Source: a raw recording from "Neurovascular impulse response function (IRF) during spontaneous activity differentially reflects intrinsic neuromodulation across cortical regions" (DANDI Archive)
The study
The authors image the dorsal cortex of awake, head-fixed mice by wide-field microscopy and ask whether the coupling between neuronal activity and blood vessels depends on neuromodulation and arousal, and whether it differs across cortical regions.

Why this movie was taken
It is one of many recordings of spontaneous activity, with no stimulus, and was not chosen for what it shows. Female Thy1-jRGECO1a mouse; one hemisphere, front up, midline at left. Four simultaneous panels of the same field, brighter meaning more, left to right: neuronal calcium (jRGECO1a), norepinephrine (GRAB-NE), total hemoglobin change (blood volume), deoxyhemoglobin change. Clip of 37.4 s near the end of the run, 188 frames about 0.2 s apart, each averaging two original frames. Pupil diameter (run median 0.20 of eye diameter) was recorded at 0.27-0.30 in the first 7.5 s and 0.18-0.20 in the last 7.5 s; whisking was highest at about 1.5-4.5 s. Processed change-from-baseline movies, lightly smoothed, black outside the brain mask; no motion or bleaching correction was added. Single cells are not resolved; scale not recorded. In panels 1-2, vessel outlines or dimming as vessels dilate can be artefacts.

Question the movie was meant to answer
How do calcium, norepinephrine and the two hemoglobin signals vary over time and across the cortex, and how do they relate to one another and to arousal?

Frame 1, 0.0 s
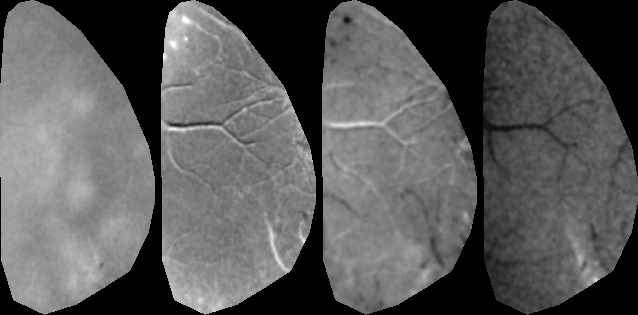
This is the dorsal cortex of an awake mouse, where neurons, a neuromodulator and blood vessels interact. Excitatory neurons carry jRGECO1a, whose signal reports calcium entry as local populations fire. Locus coeruleus axons release norepinephrine across the cortex, and GRAB-NE reports it outside the cells. Active neurons normally dilate arterioles within about a second or two. Inflow then usually outpaces oxygen use, so total hemoglobin rises and deoxyhemoglobin is washed out. Norepinephrine can also constrict vessels, so the same firing may yield different blood responses as arousal changes; spontaneous activity lets the authors compare them.

The mouse starts in a relatively aroused state, its pupil well above the run median. Neuronal calcium is uneven, raised in a broad medial zone and in discrete lateral and posterior patches, probably separate sensory and association areas. The whole hemisphere is well oxygenated, with deoxyhemoglobin about 3 µM below baseline. A large tree joining the midline is lower still, by about 4.6 µM, while holding more total hemoglobin than baseline. It is probably a vein draining toward the sagittal sinus, carrying well-oxygenated blood after an earlier rise in flow. A posterolateral strip is only about 1.5 µM below baseline, so oxygen balance differs regionally. GRAB-NE is fairly even between vessels; its vessel outlines are likely hemodynamic artefact, and one frame cannot show whether norepinephrine is rising or falling.

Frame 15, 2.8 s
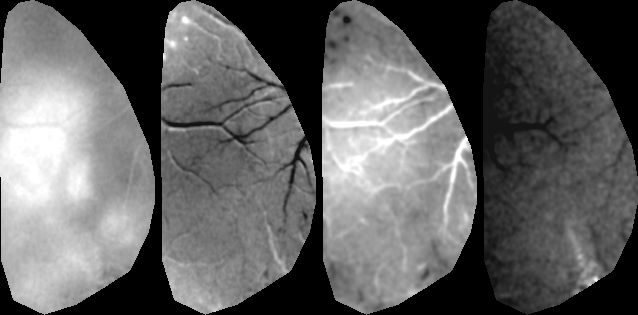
Neurons across the medial and central cortex fire together, and the vessels follow with a clear functional hyperemia. Calcium jumps by 0.4 s, dips at 1.2 s, rebounds briefly at 1.8 s and surges again by 2.8 s, while frontal cortex stays comparatively low. The first surge precedes the whisking maximum and the second overlaps it, so movement-related drive probably contributes.

Total hemoglobin first rises diffusely over the active tissue at about 1.0 s. Trees entering from the lateral edge then fill strongly by 2.0-2.4 s and ease slightly by 2.8 s. They are probably middle cerebral artery branches, since they gain volume with little deoxyhemoglobin change; dilation spreading upstream from active tissue would fit this order.

Deoxyhemoglobin responds last. At 0.8-1.0 s the midline tree barely differs from the tissue around it, both still 2-3 µM below baseline; it then falls to about 5 µM below by 2.4 s, followed by medial tissue. This supports its identity as a vein and suggests inflow now exceeds oxygen use. GRAB-NE dims between vessels, but rising blood absorption could cause this, so norepinephrine's direction remains unclear.

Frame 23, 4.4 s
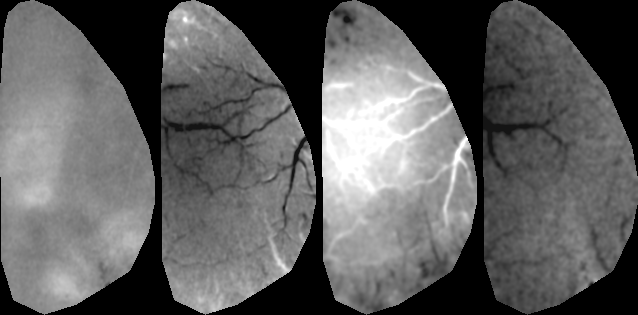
The neurons' second surge peaks and collapses while its blood response is still building, the expected lag of neurovascular coupling. Medial calcium peaks at about 3.0-3.4 s, and posterior cortex fires in two bursts, at 3.0-3.2 s and again at 4.2 s. By 4.4 s most of the hemisphere has fallen back steeply, while a small medial focus and the posterior and posterolateral populations stay raised.

Total hemoglobin changes little until 3.8 s, then floods medial and central tissue by 4.2-4.4 s, about a second after the calcium peak. The lateral arteries were already full, so arterioles and capillaries within the tissue are probably taking up the added volume. Posterior cortex fired too but its outer margin loses volume, so coupling here is regionally uneven, perhaps through delay or constriction.

Tissue deoxyhemoglobin climbs partly back toward baseline, possibly from renewed oxygen use, while the midline vein stays well oxygenated. GRAB-NE brightens over the whole hemisphere, from about 0.5 to 1.4% between 2.8 and 4.0 s, although blood volume stays nearly constant. Absorption cannot easily explain that, so norepinephrine is probably rising with the whisking and large pupil. It dims again at 4.4 s as volume peaks, where absorption can mask it.

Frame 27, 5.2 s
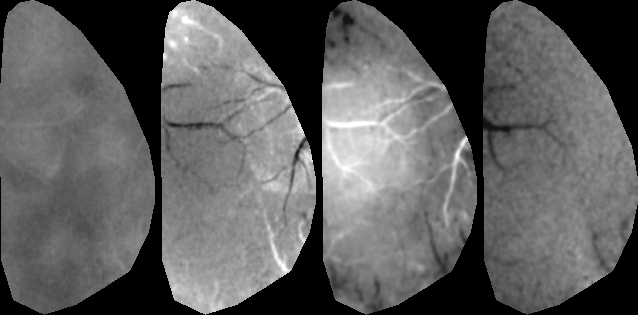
The neurons fall quiet across the hemisphere while tissue blood volume recedes, so the hyperemia is now following the earlier medial calcium decline. Posterior and posterolateral populations hold their calcium through 4.8 s, with a brief extra posteromedial patch, then drop sharply by 5.2 s.

Total hemoglobin stays high over medial tissue through 4.6 s, then fades from 4.8 s, probably as arterioles regain tone and capillaries empty. The midline tree and lateral arteries stay full, so the large vessels now stand out; for the presumed vein, this fits blood leaving the tissue downstream. Deoxyhemoglobin rises in tissue after 4.8 s and the vein's deficit narrows, consistent with weakening washout.

GRAB-NE brightens, including a lateral patch at 5.2 s. Norepinephrine may be rising there, but local blood volume is falling, so reduced absorption could explain it.

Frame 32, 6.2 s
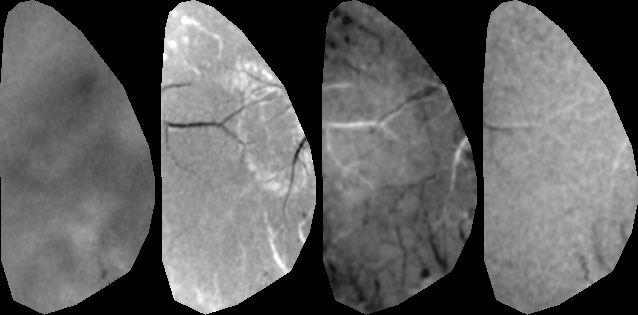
The cortical vessels move from fading hyperemia to widespread loss of blood volume and oxygenation. Total hemoglobin falls gradually until 5.6 s, then faster; medial tissue loses most, about 2 µM by 6.2 s, while posterior cortex reaches the lowest level. Thin lateral arteries fade, and a branch crossing the central cortex turns from fuller to emptier than the surrounding tissue by 6.0 s, so some arteries are probably constricting, not just draining. The large lateral artery dims but stays fuller than its surroundings. Deoxyhemoglobin rises almost everywhere and the midline vein loses nearly all its deficit by 6.2 s, as expected when inflow no longer outpaces oxygen use.

Neurons are not simply silent: a lateral population, with a smaller central and medial one, fires briefly at 5.6 s, then posterior patches brighten from 6.0 s. No hyperemia follows yet, though the usual lag has hardly elapsed.

GRAB-NE brightens over most of the hemisphere, most strongly in anterolateral and medial cortex, where blood volume falls furthest. Reduced absorption therefore explains much of it, and the brightening gives no evidence that norepinephrine is rising and driving this constriction.

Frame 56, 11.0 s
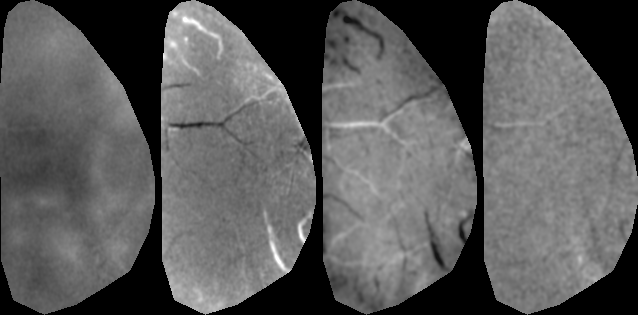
The cortex goes through another round of firing and hyperemia, then a brief lateral burst precedes a second recovery of blood volume. At 7.0 s volume is low and the midline vein's deoxyhemoglobin deficit has become an excess of about 2 µM, so oxygen extraction now outweighs delivery. Medial neurons fire from 7.4 s, peaking at 7.6 s, and posterior neurons through 8.6 s; volume is already rising, peaks medially near 8.6 s, and deoxyhemoglobin reaches its low with it, repeating the earlier washout.

Volume sinks again to 10.2 s and venous deoxyhemoglobin rises. At 10.0 s lateral and anterolateral neurons fire in a short burst, with weak medial and posterior activity following. Volume recovers from 10.4 s, fastest laterally, so local coupling fits this refill. It also spreads to medial and central tissue with low calcium, so a shared vascular drive probably adds to it. The posterolateral artery stays emptier than the tissue around it but refills partly by 11.0 s with everything else.

The lateral GRAB-NE patches fade at 8.6 s, return by 10.2 s and vanish at 11.0 s, largely opposite to blood volume, so these fast swings are probably hemodynamic artefact.

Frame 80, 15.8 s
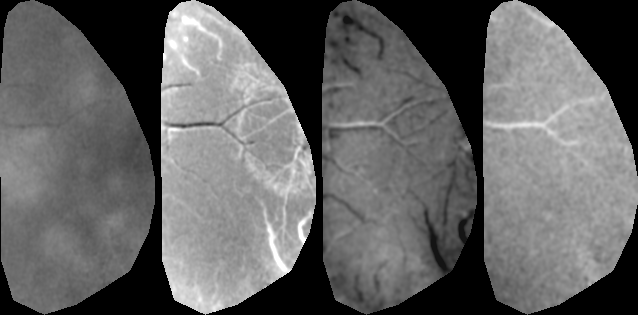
The cortex's blood volume now swings up and down over most of the hemisphere, while neuronal firing moves between regions. Total hemoglobin is low at 11.8-12.2 s, recovers partly at 12.8 s and more at 14.2 s, then drops again by 15.0 s. Neurons fire in anterolateral cortex at 11.8-12.6 s and posteriorly at 13.2-15.0 s, strongest near 13.6 s, then medially. A brief rise at 13.2 s also reaches medial and central cortex, so the broad 14.2 s recovery may partly be its delayed response. A shared vascular rhythm probably overlies local coupling, which still shows posteriorly, where active tissue keeps relatively more volume.

The posterolateral artery and thin lateral branches stay emptier than surrounding tissue and are most depleted at 15.0-15.8 s, suggesting sustained constriction. The midline vein's deoxyhemoglobin peaks at 12.4 s and again at 15.6 s, each within about half a second of a volume low, as expected when reduced inflow lets tissue extract more oxygen. Its own volume sinks slightly below baseline, though it stays fuller than neighbouring tissue, so its blood is mainly losing oxygen.

Lateral GRAB-NE again fades when volume recovers, supporting artefact. Its wider brightening at 15.8 s, despite slight medial refilling, could include some norepinephrine release.

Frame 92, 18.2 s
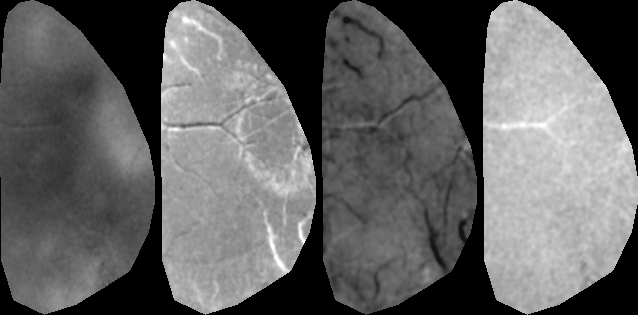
The cortex's blood volume completes another broad fill-and-empty cycle, while firing passes to other regions. Total hemoglobin rises by 16.2 s and peaks near 16.4-16.6 s, mainly medially and posteriorly. The modest medial and posterolateral firing at 15.8 s may contribute, but the refill extends beyond it. The midline vein's deoxyhemoglobin excess becomes a deficit of about 2 µM by 17.0 s, as expected from washout; after volume bottoms near 17.8 s, deoxyhemoglobin is high across tissue and vein at 18.2 s and still rising. Volume peaks now recur about every 2-3 s, faster than the roughly 0.1 Hz vasomotion known from other work, so repeated neural or arousal drive is also plausible.

Neurons over much of the hemisphere fire briefly at 17.4 s, most strongly anterolaterally and posteriorly, then a lateral population by 18.2 s, with no clear hyperemia yet. The posterolateral artery partly refills before emptying again, so its constriction is modulated rather than steady. GRAB-NE loses its lateral ring at peak volume and regains it as volume falls, again favouring artefact.

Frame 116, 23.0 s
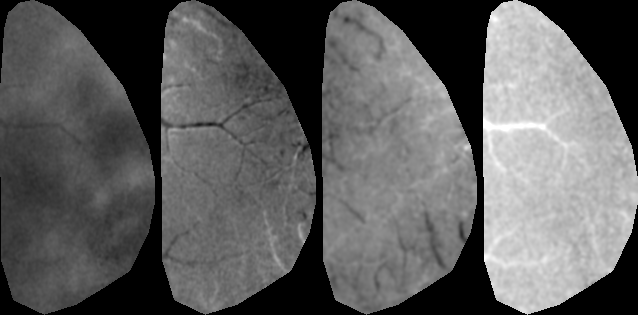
The cortical vessels keep emptying and refilling, with oxygenation lagging behind. Lateral tissue that fired at 18.2 s regains volume ahead of the hemisphere average, and posterior neurons fire at 18.8-19.0 s before the same tissue becomes the fullest at 19.4 s, both consistent with local functional hyperemia within a broad refill. A lateral burst at 19.8 s is followed at 20.6 s by general emptying, so a broader constriction probably overrides local drive.

Volume partly recovers at 21.4-21.6 s, dips at 22.4 s just as calcium rises weakly and briefly over much of the hemisphere, and returns broadly by 23.0 s. Deoxyhemoglobin peaks at 18.8 s and 22.6 s, over nearly the whole hemisphere and in the midline vein, 0.2-0.8 s after the volume lows. These vessels probably still carry blood deoxygenated during low flow. A lateral tree gains deoxyhemoglobin at 22.2-22.4 s, so my identification of all lateral vessels as arteries may be wrong.

GRAB-NE still mirrors blood volume, and its one-frame jumps at 20.6 and 22.4 s, when the posterolateral artery also seems to empty suddenly, may be movement. At equal blood volume, however, GRAB-NE is now lower, about 0.9% against 1.6% over 5-18 s. Norepinephrine is therefore probably declining as the pupil narrows.

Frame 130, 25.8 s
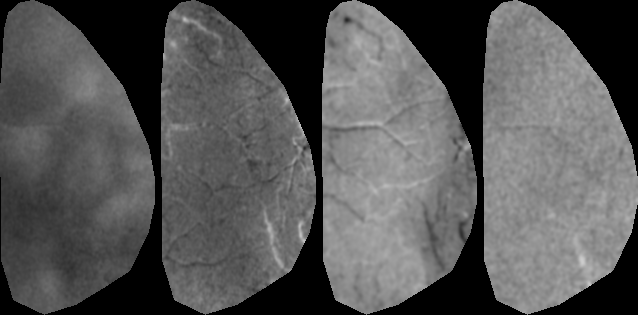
The cortex empties and refills again, and the refill includes what looks like local functional hyperemia. Volume recovery continues to 23.2-23.6 s, then falls to a low at 24.2-24.4 s, when a branch entering anterolaterally empties sharply, probably an artery constricting. Tissue and midline-vein deoxyhemoglobin peak with or just after that low.

Central neurons fire at 24.0-24.2 s, and a vessel supplying that area gains volume centrally by 24.8 s and out to the lateral edge by 25.4 s, as expected if dilation spreads upstream along an artery. Lateral neurons then fire at 24.8 s. Posterior tissue also refills by 25.8 s; its neurons were mostly quiet except for a single brief burst at 24.2 s, so local coupling and shared vascular drive may both contribute. The vein swings to a deoxyhemoglobin deficit with raised volume, fitting washout, while the posterolateral artery stays depleted.

Deoxyhemoglobin's near-uniform fall between 23.0 and 23.4 s is fast for washout, so a field-wide signal fluctuation may contribute. GRAB-NE brightens laterally around the emptied branch at 24.4 s, again favouring hemodynamic artefact.

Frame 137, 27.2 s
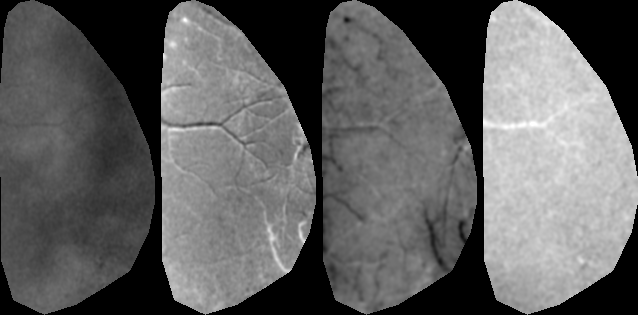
The cortex swings from refilling to a broad loss of blood volume, and its blood loses oxygen with a slight delay. Total hemoglobin falls across most of the hemisphere, fastest between 26.2 and 26.8 s. Deoxyhemoglobin rises from 26.4 s, and the midline vein goes from deficit to excess by 26.8 s, strengthening by 27.2 s, as expected when slower inflow lets tissue extract more oxygen.

Lateral neurons fire in a large burst at 26.2 s that shrinks to a small focus by 26.4 s; activity then appears in anteromedial, central and posterior patches before widespread quiet from 27.0 s. From 26.6 s the lateral tissue keeps about 0.3-0.5 µM more volume than the hemisphere average, so a local hyperemia probably does follow, partly masked by the shared constriction.

GRAB-NE brightens as volume falls, then jumps almost everywhere at 27.0 s with little further volume loss. Norepinephrine release is possible, but paired dark and bright vessel edges suggest brain movement. Such edges also make my earlier readings of single-vessel volume less certain.

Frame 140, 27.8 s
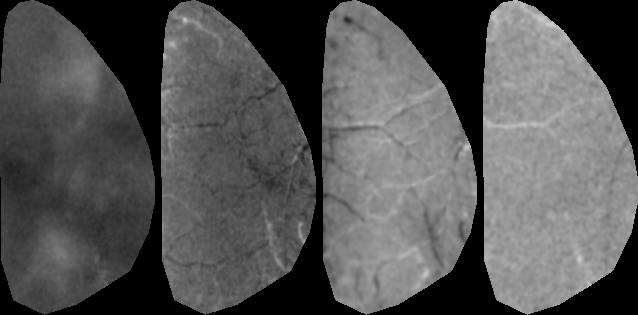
The cortical vessels refill and the blood regains oxygen after the low of the previous note. Total hemoglobin rises through 27.4 and 27.6 s over most of the hemisphere. By 27.8 s, thin branches reaching from the lateral edge into central and posterior cortex stand out as fuller, probably arteries dilating. The posterolateral artery stays depleted, though less so. Deoxyhemoglobin peaks at about 27.4 s, including in the midline vein, then drops by 27.8 s as renewed inflow washes it out, though the vein keeps a small excess.

The refill may partly be the pending response to the lateral and central firing of about 26.2-26.8 s, but its breadth suggests shared drive too. New firing at the lateral margin at 27.4-27.6 s, then anterolaterally and posteriorly by 27.8 s, is mostly too recent to explain it.

GRAB-NE drops sharply by 27.4 s as the doubled vessel edges fade, probably too fast for norepinephrine clearance, so the 27.0 s jump was likely movement. Its later dimming follows refilling, again consistent with absorption.

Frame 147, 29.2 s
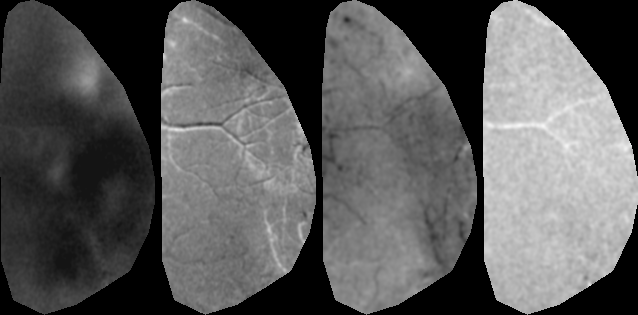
The cortex's refill peaks near 28.0 s and reverses into constriction, strongest laterally, while tissue that has recently fired is relatively spared. A thin lateral branch and its neighbours are fuller than surrounding tissue at 28.0 s but emptier by 28.8 s, so these arteries are probably constricting actively.

Anterolateral neurons stay active from 27.8 to 29.2 s, and the same tissue gains blood volume at 29.0-29.2 s while lateral cortex remains depleted. This about 1 s delay fits local functional hyperemia. Posterior tissue, active until about 28.0 s, also keeps more volume. A lateral burst at 28.8 s is too recent to judge; by 29.2 s it has given way to a deep calcium trough there, as if the local population falls silent together.

The midline vein moves from deoxyhemoglobin excess to a deficit of about 1 µM by 28.2-28.4 s, the delayed washout, then back to strong excess by 29.2 s as inflow falls. Its volume drops about 1 µM below baseline, as in earlier lows, so it is not always held full.

GRAB-NE brightens as volume falls, first laterally, again favouring absorption; paired vessel edges at 29.2 s suggest renewed movement.

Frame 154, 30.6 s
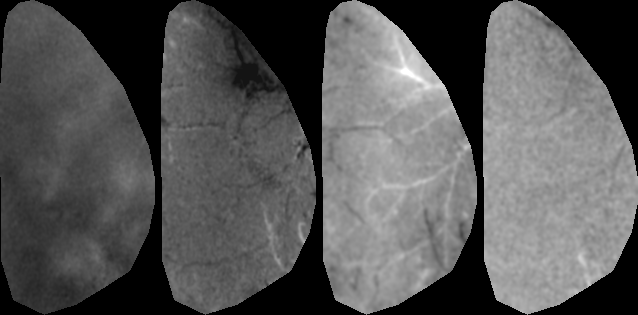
Sustained anterolateral firing now brings on the clearest local functional hyperemia of the clip so far, and other arteries then join it. Neurons there stay active through 29.6 s and fall quiet by 29.8 s. Their tissue and branching vessels keep filling from 29.4 s, peak at about 2.8 µM above baseline at 30.2 s and stay full at 30.6 s, outlasting the calcium. Lateral arteries start filling at 30.0 s, and a long branch into central cortex stands out by 30.4 s. This may include the pending response to the 28.8 s lateral burst, but its breadth suggests shared dilation too. The posterolateral artery remains depleted.

Deoxyhemoglobin stays high until 29.6 s, then falls across tissue; the midline vein loses its excess by 30.6 s, consistent with washout following inflow. Posteromedial firing at 30.0-30.2 s shows no distinct hyperemia yet.

GRAB-NE collapses over the swollen anterolateral vessels and is still near its minimum there at 30.6 s, although the wider field partly recovers. Absorption probably explains that local loss; the wider dimming leaves norepinephrine unresolved.

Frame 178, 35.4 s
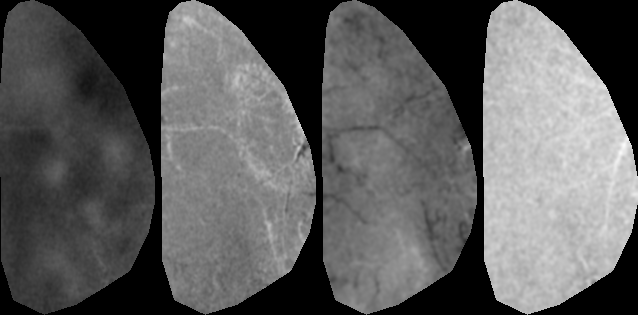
The cortical vessels go through another cycle, constricting after the anterolateral hyperemia, refilling, then emptying again. Most lateral arteries lose volume by 31.4 s, while the anterolateral vessel fades more slowly. The midline vein shows a deoxyhemoglobin deficit at 31.0-31.4 s, probably delayed washout, then a marked excess at 32.0-32.2 s after inflow has dropped.

Anterolateral neurons fire weakly at 31.2-31.6 s and again from 32.8 to 33.4 s. Nearby anterolateral and lateral branches fill from 33.8 s and peak at 34.2 s, a delay of about 1 s that fits neurovascular coupling. The anterolateral tissue reaches about 1.9 µM, two-thirds of its level at 30 s, although this firing was weaker and less than half as long. More posterior arteries fill too, so shared dilation contributes. By 35.2-35.4 s volume has collapsed, most deeply laterally, where calcium also falls briefly to its floor at 35.2 s. Deoxyhemoglobin is high although only scattered neuronal foci remain.

A lateral-margin vessel I treated as arterial now carries excess deoxyhemoglobin, so it may be, or overlie, a vein. The pupil is small in this period, yet GRAB-NE brightens as volume falls, again favouring absorption over norepinephrine.

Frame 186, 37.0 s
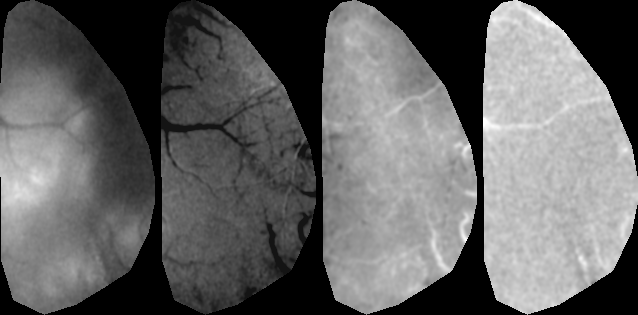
Neurons across medial and central cortex suddenly fire together, the broadest surge since about 3 s, while the vessels are already refilling. Until then activity was sparse: a lateral population fired at 36.2-36.4 s and was quiet by 36.8 s. By 37.0 s medial calcium has leapt by about 6% within 0.2 s, with posterior and posterolateral patches joining and frontolateral cortex left out. The pupil was small through this period, so such synchrony needs no sustained high arousal, though brief arousal or movement could have triggered it.

Total hemoglobin bottoms near 35.2-35.6 s and recovers from 36.0 s, so the surge cannot have started this refill, and its own hyperemia is still to come. The anterolateral branch fills by 36.8 s, perhaps partly from the lateral burst. Deoxyhemoglobin in the midline vein peaks at 36.0-36.2 s, then eases with washout.

The posterolateral artery has refilled to baseline by 36.2 s, then jumps well above it at 37.0 s, while total hemoglobin rises nearly everywhere and GRAB-NE darkens sharply over many vessels. A step within 0.2 s, just after paired edges at 36.8 s, is too fast for dilation, so movement probably exaggerates it. GRAB-NE falls no more than the added blood would predict, giving no sign of norepinephrine release with the surge.

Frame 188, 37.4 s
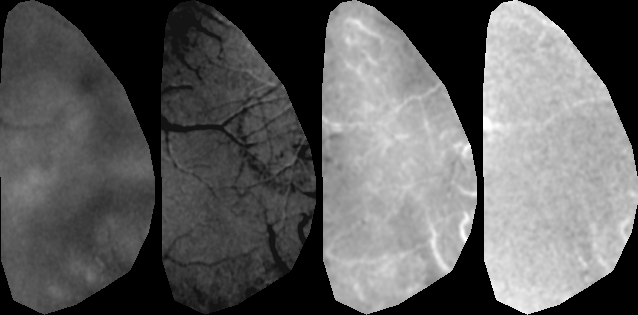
The neurons' synchronous surge ends almost as fast as it began, while the vessels keep filling. Medial and central calcium falls steeply by 37.4 s, leaving a weak medial focus and posterior patches as a faint lateral band appears. Firing has therefore probably stopped or become sparse, leaving residual calcium to clear, though rising blood absorption may deepen the dimming.

Total hemoglobin rises over medial and central tissue, and fine branches in frontal, central and posterior cortex stand out. This continues the refill that preceded the surge; early functional hyperemia may now add to it, but the clip ends before the usual lag of about 1 s can be tested. The posterolateral artery stays full, but the doubled-edge shift of the vessels has also settled into a new steady state, so real dilation and a lasting small displacement cannot be separated. The midline vein's deoxyhemoglobin excess rises again at 37.2 s, to about 2.4 µM, and weakens by 37.4 s; the movement leaves this brief rise uncertain.

GRAB-NE dims as volume rises, again consistent with absorption, with no separate change that would show norepinephrine moving.

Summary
Firing neurons take up calcium and normally dilate nearby arterioles; inflow then adds hemoglobin and, with a delay, washes out deoxyhemoglobin. The mouse began fairly aroused. Medial and central neurons fired in two surges (0.4-3.4 s), and tissue blood volume rose after each, peaking near 4.4 s, while GRAB-NE also rose (2.8-4.0 s). The whole hemisphere and the presumed midline vein stayed well oxygenated until volume collapsed by 6.2 s. A second round of firing and hyperemia followed at 7.6-8.6 s.

From about 10 s, firing moved between smaller regional patches, while blood volume rose and fell over most of the hemisphere every 2-3 s. Venous deoxyhemoglobin usually peaked 0.2-1.0 s after each volume low. Local coupling still emerged: sustained anterolateral firing (27.8-29.6 s) preceded a strong anterolateral hyperemia peaking at 30.2 s. As the pupil narrowed, GRAB-NE drifted down beneath its fast swings. Near the end, the pupil was small, yet a broad medial surge appeared at 37.0 s and faded by 37.4 s while the vessels were already refilling. The clip ends before its own response could be seen.

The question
Partly answered. Calcium was regional and changed within 0.2 s; blood volume was shared across most of the hemisphere, with deoxyhemoglobin following it. Once that shared swing is set aside, anterolateral, lateral and posterior tissue each gained volume about 0.6-1.2 s after its own firing (7-11 bursts each), so coupling persisted even when a general constriction hid it, as after the lateral burst at 26.2 s. It was uneven in size, weakest posteriorly, and in places the refill also covered tissue with little firing (11.0 s).

GRAB-NE carries two things. Its fast swings mirror blood volume without delay and look like absorption, which other work shows can be as large as true sensor signals (PMC12119086). At equal blood volume, its level still falls, from about 1.6% at 5-18 s to 0.4% after 23 s, alongside the pupil. Norepinephrine therefore probably declined with arousal, in line with the known link between pupil and noradrenergic axons (PMC5105162). Calcium and venous oxygenation fell over the same time, so the clip cannot say whether norepinephrine changed the coupling, and the 37.0 s surge occurred with a small pupil.

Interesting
1. As the pupil narrows, volume-matched GRAB-NE and calcium fall and the midline vein shifts from a deoxyhemoglobin deficit (0.0 s) to frequent excess (18.8, 22.6, 29.2 s). Arousal may hold norepinephrine, firing and resting flow up together. In another run of this mouse both pupil dilations came with raised volume-corrected GRAB-NE and low deoxyhemoglobin, so a one-way bleaching drift is not enough to explain it. Confidence is moderate for the association and low for the cause. A norepinephrine-insensitive control sensor with laser speckle flow imaging across many pupil transitions would test it.

2. Blood volume rises and falls broadly every 2-3 s, faster than classic vasomotion and often beyond the active patches. A shared drive, such as blood pressure, autonomic tone or breathing, could act on the arteries. Confidence is moderate for the pattern and low for the source. Recording respiration and blood pressure, and checking the full frame rate for aliasing, would help.

3. The anterolateral burst lasting about 2 s gave a large hyperemia (2.8 µM), while the weaker, shorter firing near 33.0 s still reached 1.9 µM, helped by a shared refill. Vessels may respond less than proportionally to firing duration, or background tone may gate them. Confidence is low, with two events. Optogenetic stimulation of varied duration at different vascular phases would separate these.

